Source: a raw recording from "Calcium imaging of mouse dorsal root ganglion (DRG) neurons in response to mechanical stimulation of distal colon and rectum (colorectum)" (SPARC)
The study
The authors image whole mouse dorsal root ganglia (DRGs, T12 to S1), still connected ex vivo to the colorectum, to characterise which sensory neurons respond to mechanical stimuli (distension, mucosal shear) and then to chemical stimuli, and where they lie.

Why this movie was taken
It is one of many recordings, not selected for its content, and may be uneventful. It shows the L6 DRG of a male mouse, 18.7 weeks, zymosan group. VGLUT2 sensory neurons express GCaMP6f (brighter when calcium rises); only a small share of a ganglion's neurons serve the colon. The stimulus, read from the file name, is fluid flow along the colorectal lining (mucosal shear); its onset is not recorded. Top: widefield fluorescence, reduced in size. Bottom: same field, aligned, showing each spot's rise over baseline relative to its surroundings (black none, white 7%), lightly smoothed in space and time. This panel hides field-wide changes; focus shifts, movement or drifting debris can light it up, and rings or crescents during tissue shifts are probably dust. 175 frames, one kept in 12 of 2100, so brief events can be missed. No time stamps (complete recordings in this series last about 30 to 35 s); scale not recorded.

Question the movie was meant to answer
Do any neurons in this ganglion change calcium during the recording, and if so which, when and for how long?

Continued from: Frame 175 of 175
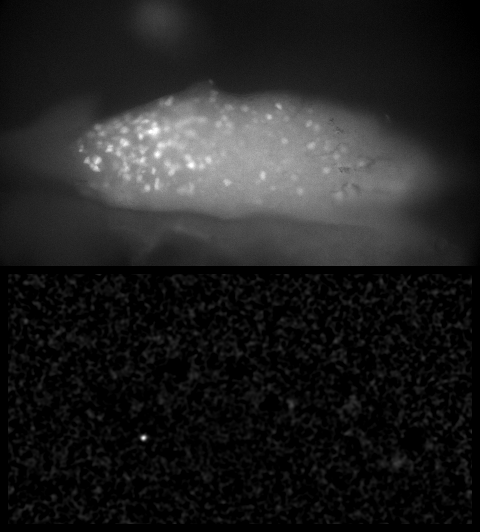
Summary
The L6 ganglion houses sensory somata, and spikes reaching them open voltage-gated calcium channels and brighten GCaMP6f until calcium is extruded and buffered. Assuming the recording lasts 30 to 35 s, a few neurons probably fired in prolonged bouts while nearly all others stayed quiet. The ganglion itself supplies a likely clock: it lies still until about 6 s, shifts repeatedly by a fraction of a soma's width until about 26 s, then settles. Most other shear recordings of the series that I compared move over nearly the same span, so this probably marks the flow. Two neurons were already active before it: a mid-ganglion cell that stayed high until about 18 s and gave a weak two-second rise near 30 s, and a cell among the crowded somata that faded over about the first ten seconds. A neuron near the upper edge switched on within half a second of the movement, stayed elevated with several dips but no return to baseline, and faded over a few seconds after the tissue settled. A cell between mid-ganglion and the strands rose from about 12 s, strengthened sharply near 14 s, and fell as the movement ended; a weaker signal returned there at 28 to 31 s, perhaps from an overlapping soma. A cell at the lower margin of the crowded somata climbed slowly from about 15 s to the end.

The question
Largely answered. Yes: five compact neurons probably changed calcium. Mid-ganglion: from before frame 1 to about 101, and weakly around 156 to 166. Early cell among the crowded somata: from before frame 1 to about 55. Upper edge: about 32 to 155, peaking at 23% above its surroundings, with dips near 54, 112 and 136. Between mid-ganglion and the strands: about 60 to 146, strongest near 84, and a weaker signal from about 149 to 163. Lower margin: from about 75 to 175, cut off by the end. Less certain are an intermittent site toward the strands (peaks near 33 and 54 to 60), a faint spot below mid-ganglion (most clearly 133 to 171) and a faint patch toward the strands late on. The broad sites near the strands and at the upper margin that appeared and went with the movement are probably displaced tissue. A brief patchwork over the crowded somata near frame 40 came from a field-wide loss of light. Flow onset is not recorded, so assignment to shear rests on the inferred movement window, and the sampling could miss brief transients.

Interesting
1. The upper-edge neuron is the best candidate for a shear response. It turns on with the movement, its two neighbouring somata do not change, and its dips are absent from the sites that merely track displacement. In a distension recording of the same field, a signal at the same place rises with each of four bouts of movement that look like pressure steps. A cell answering both stimuli would be a muscular-mucosal afferent, 18% of L6 colorectal afferents in one study (PMC6513768). I am fairly confident of the timing, less so of the class. Recorded pump signals and repeated flow would test it.

2. Calcium plateaus last many seconds in cells that started before the movement. They suggest ongoing firing, which in vivo imaging also finds in somatic ganglia during inflammatory pain (PMC11017743). In this preparation spikes were reported to be resolved up to 4 Hz but to merge at 8 Hz (PMC6513768), so a plateau may hide a fast train, all the more with one frame in 12 kept. I am moderately sure of the plateaus, not of their cause. Tetrodotoxin, no-flow recordings and saline animals would separate spiking from slow clearance and any zymosan effect.

3. The upper-edge cell and the cell toward the strands dip and recover together near frame 112, then part company. Shared afferent drive, a focus shift or chance could do this, and so could coupling through satellite glia, whose gap junctions increase in colitis (PMC4602093). My confidence is low, since it happened once. Correlation analysis at the full frame rate and gap-junction blockers would test it.

